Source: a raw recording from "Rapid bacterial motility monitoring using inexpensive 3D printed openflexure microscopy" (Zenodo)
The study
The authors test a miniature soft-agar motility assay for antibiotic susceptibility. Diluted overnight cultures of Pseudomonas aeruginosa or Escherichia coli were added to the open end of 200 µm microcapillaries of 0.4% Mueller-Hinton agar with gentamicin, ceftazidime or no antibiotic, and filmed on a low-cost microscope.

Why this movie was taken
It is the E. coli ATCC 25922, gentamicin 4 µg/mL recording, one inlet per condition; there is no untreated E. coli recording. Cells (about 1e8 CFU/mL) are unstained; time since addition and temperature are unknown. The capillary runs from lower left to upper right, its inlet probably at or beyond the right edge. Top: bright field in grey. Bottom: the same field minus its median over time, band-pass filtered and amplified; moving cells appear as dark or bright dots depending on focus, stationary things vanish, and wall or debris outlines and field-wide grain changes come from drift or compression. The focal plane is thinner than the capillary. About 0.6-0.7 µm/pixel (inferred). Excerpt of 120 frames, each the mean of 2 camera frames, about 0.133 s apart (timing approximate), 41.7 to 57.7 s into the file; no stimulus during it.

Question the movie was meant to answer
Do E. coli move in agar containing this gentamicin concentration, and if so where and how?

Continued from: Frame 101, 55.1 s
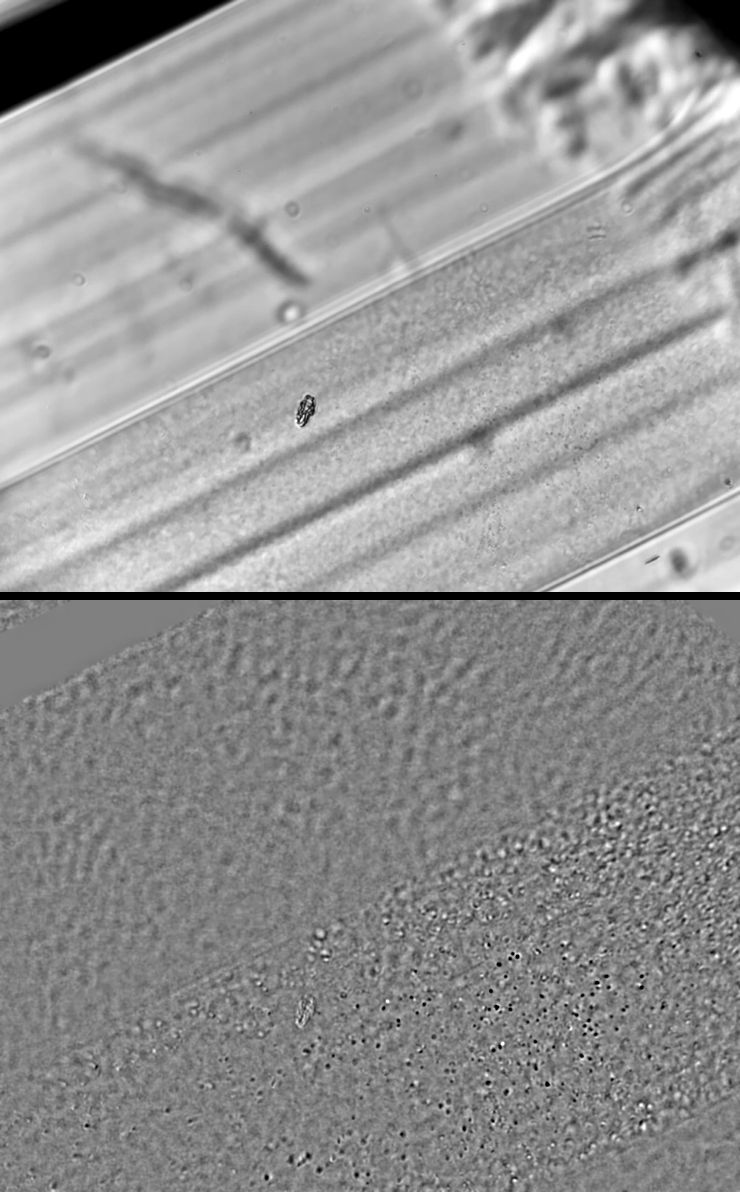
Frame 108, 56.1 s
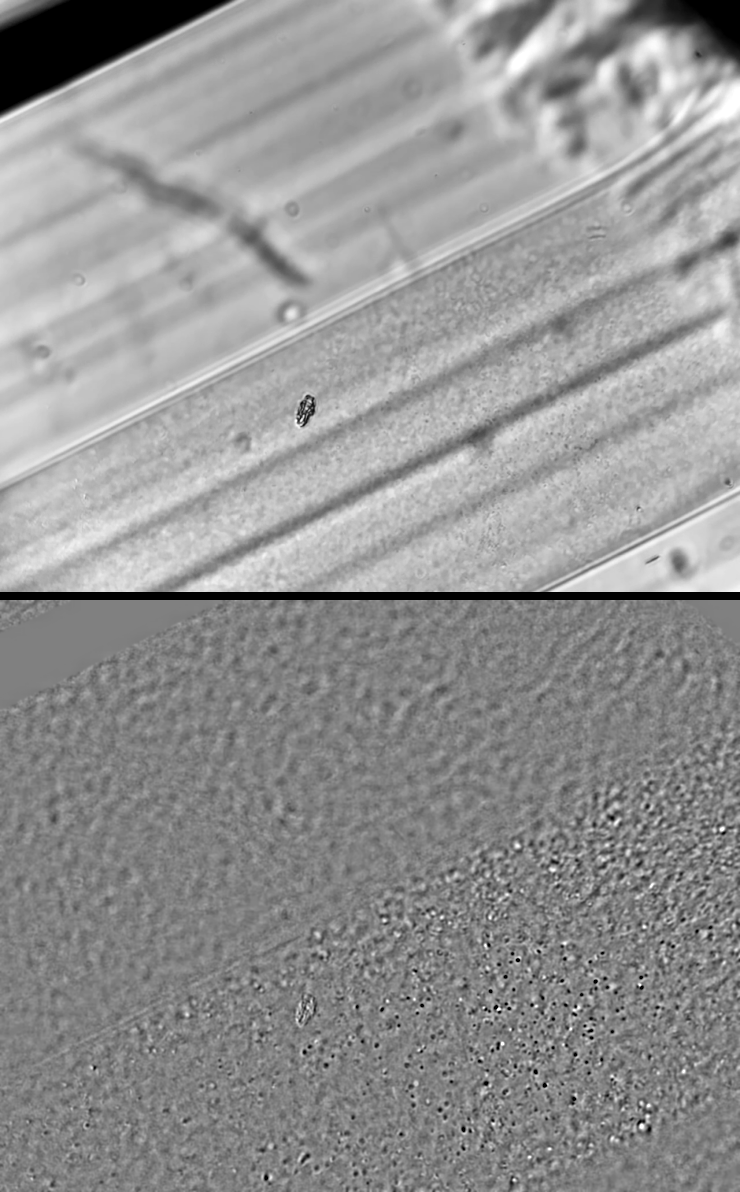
The current still carries cells inward, and the side-wall group from 55.1 s proves to have made only a transient change. Its signal weakens by 55.7 s and stays weak when the debris outline returns at 55.8 s. Another wall cell, nearer the presumed inlet, has darkened by about 55.5 s and stays dark through 56.1 s with little travel, which fits a change of depth or focus. Among compact cells, eight move more than 3 µm inward in 0.9 s, the fastest about 7 µm.

This helps explain how the cells got here. Cells lie across most of the roughly 400 µm of lumen in view. At about 0.4 µm²/s, a non-swimming cell would take hours to diffuse even 100 µm, and agar would slow it further. Carried at 1-4 µm/s, it would cover 100 µm in roughly half a minute to two minutes. The drift seen here, if it has been running since loading, could therefore have placed the deeper cells without any swimming, although earlier swimming may have helped. Their position alone does not show that they swam in gentamicin.

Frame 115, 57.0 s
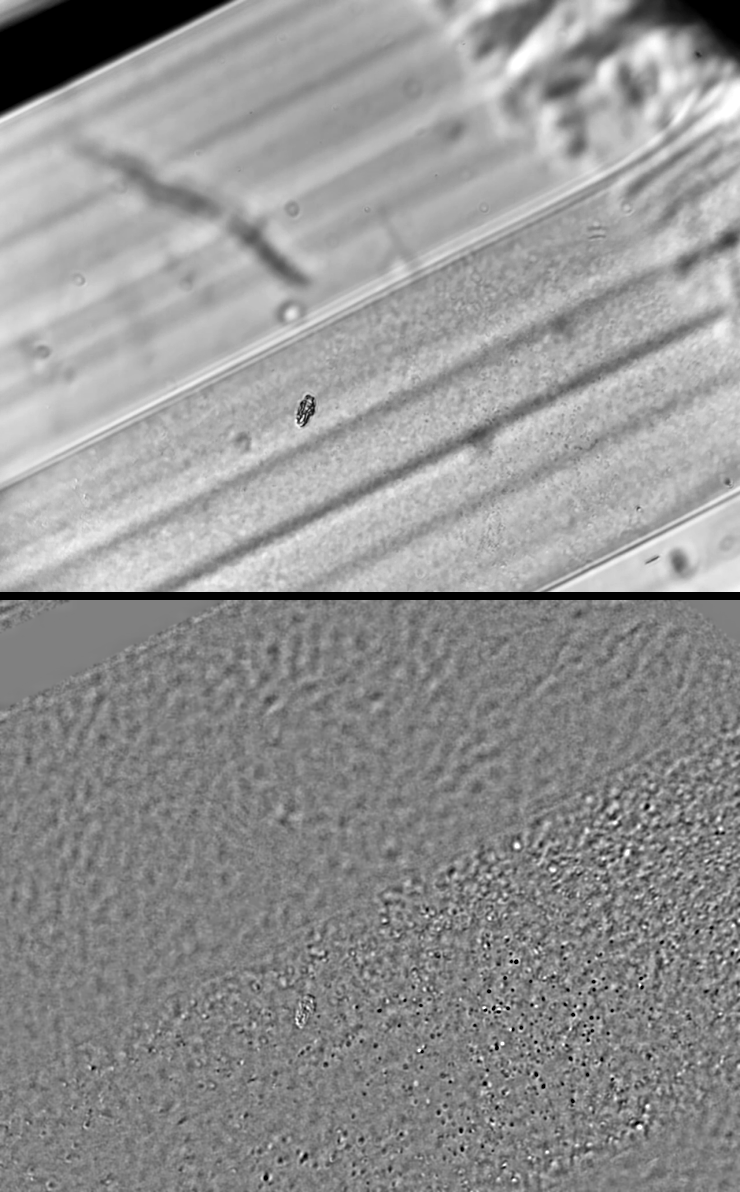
The cells keep drifting inward, typically by 0.6 µm in 0.9 s, with the fastest near 7 µm. Neighbours change spacing because they move at unequal speeds, with Brownian jostling added. Many blurred cells along the wall and toward the presumed inlet gain contrast together from about 56.5 s, just as the wall outline returns. That joint change is drift of the view or refocus, not a burst of activity.

The drug dose reaching each cell is also less certain than the nominal 4 µg/mL. Standard MICs are measured at about 5e5 cells/mL, some 200 times fewer than here, and in other work dense populations can tolerate more aminoglycoside. Acidic groups in agar can also bind positively charged gentamicin. If the liquid moving in from the inlet is the cell suspension and lacked the drug, it could dilute the dose further. Some cells may therefore be only partly inhibited. Passive transport would in any case carry inhibited and healthy cells alike, so neither their travel nor the lack of free runs is a measure of susceptibility.

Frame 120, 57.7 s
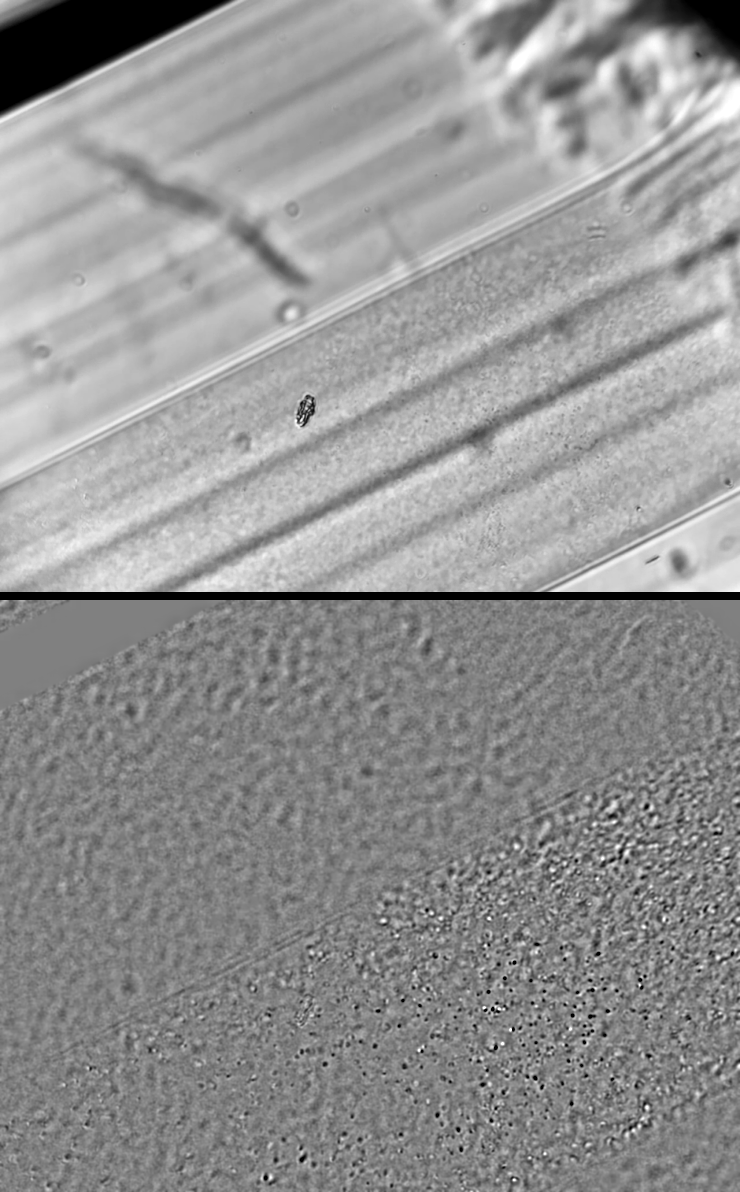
The cells end the excerpt as they began, drifting inward without a free run that I can follow. Over these 0.7 s the typical shift is 0.4 µm and the largest about 7 µm. A bright cell at the side wall, near the spot that flared at 50.8 s, dims somewhat by about 57.4 s while moving less than a micrometre; refocus could explain this as well as a depth change.

Over 16 s, the 28 cells I can follow throughout have nearly all moved deeper, by about 20 µm typically and 56 µm at most; cells that stayed still are not counted. Beyond this transport, each cell jitters with a diffusivity of roughly 0.15 µm²/s, no more than expected of a free non-swimming bacterium. Shared paths, one direction and steady speeds point to slow liquid flow. Tight agar, poor starting motility, low oxygen and gentamicin damage could each explain the missing runs. Killed cells or beads in the same gel would show whether the drift is passive, and an untreated inlet whether gentamicin matters. The movie answers where cells go and how fast, but not what their motors do.

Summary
E. coli spreads through soft agar by running through pores with flagella powered by the proton motive force. Gentamicin causes mistranslation and later membrane damage, so motors already built can outlast its first effects; with a related drug, kanamycin, susceptible E. coli lost motility over roughly one to a few hours (PMC11936031). At 41.7 s cells already occupied much of the lumen, with compact cells concentrated toward the presumed inlet.

From 41.7 to 57.7 s the cells drift deeper into the capillary. About 85% of cells followed for at least 2.7 s move inward, typically at about 0.5 µm/s, and about a tenth exceed 2 µm/s. The fastest long track covers 56 µm in 16 s. Cells at the side walls drift too. At the inlet side of the crowded patch, four cells pass one point at 44.0, 45.1, 49.6 and 54.1 s, each at about 3.5-4.5 µm/s. The debris stays within about 0.2 µm, so the stage is not moving. The cell beside the debris holds within about a micrometre until about 47 s, then slips inward. Side-wall cells change briefly at 50.8-51.6 s and 55.0-55.7 s with little travel. Speeds would be about a sixth lower if the frames are spaced 0.16 s apart.

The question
The movie answers where cells go but only partly how. Cells in agar with nominally 4 µg/mL gentamicin do move: they travel inward along mid-lumen paths and near the walls throughout 41.7-57.7 s. One shared direction, smooth winding paths, reuse of the same route at similar speed and almost no comparable outward moves point to slow liquid flow carrying them, rather than flagellar runs, which would change heading, or pore hops, which are random in direction in other media (PMC6502825). I found no sustained in-focus run near 10-20 µm/s. Runs of that kind should have been noticed in about half of cases or more while they stayed in focus, so rare or out-of-focus swimmers are not excluded. Cells that never move vanish in the subtraction, so the moving fraction is unknown. Without untreated E. coli, the movie cannot say whether gentamicin, tight agar, poor starting motility or low oxygen suppresses swimming.

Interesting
1. Cells queue along shared winding paths, as at 44.0-54.1 s, while neighbours creep or hold. I am confident of the motion and fairly confident that it is flow through fissures or a gap between gel and plastic. Evaporation at a far open end could drive it, as in other liquid-fed capillaries (PMC10116593), but this is a guess. Beads or killed cells added at the inlet, with the far end sealed or open, would test it. It matters for the assay, since carried cells could be mistaken for motile ones.

2. With the drift removed, cells jitter with a diffusivity of about 0.15 µm²/s, no more than a free non-swimming bacterium. This suggests little active motion among the tracked cells, with moderate confidence, because motors may turn without moving a confined cell. An uncoupler that collapses the proton motive force should leave both jitter and drift unchanged if they are passive.

3. Side-wall cells change for about a second without neighbours following, clearest at 50.8 s, where the cell dims but stays. Rocking or a change of depth fits. Confidence is moderate for 50.8 s and low for 55.0 s, since focus also varies. Labelled flagella and focal stacks would show whether motors contribute.

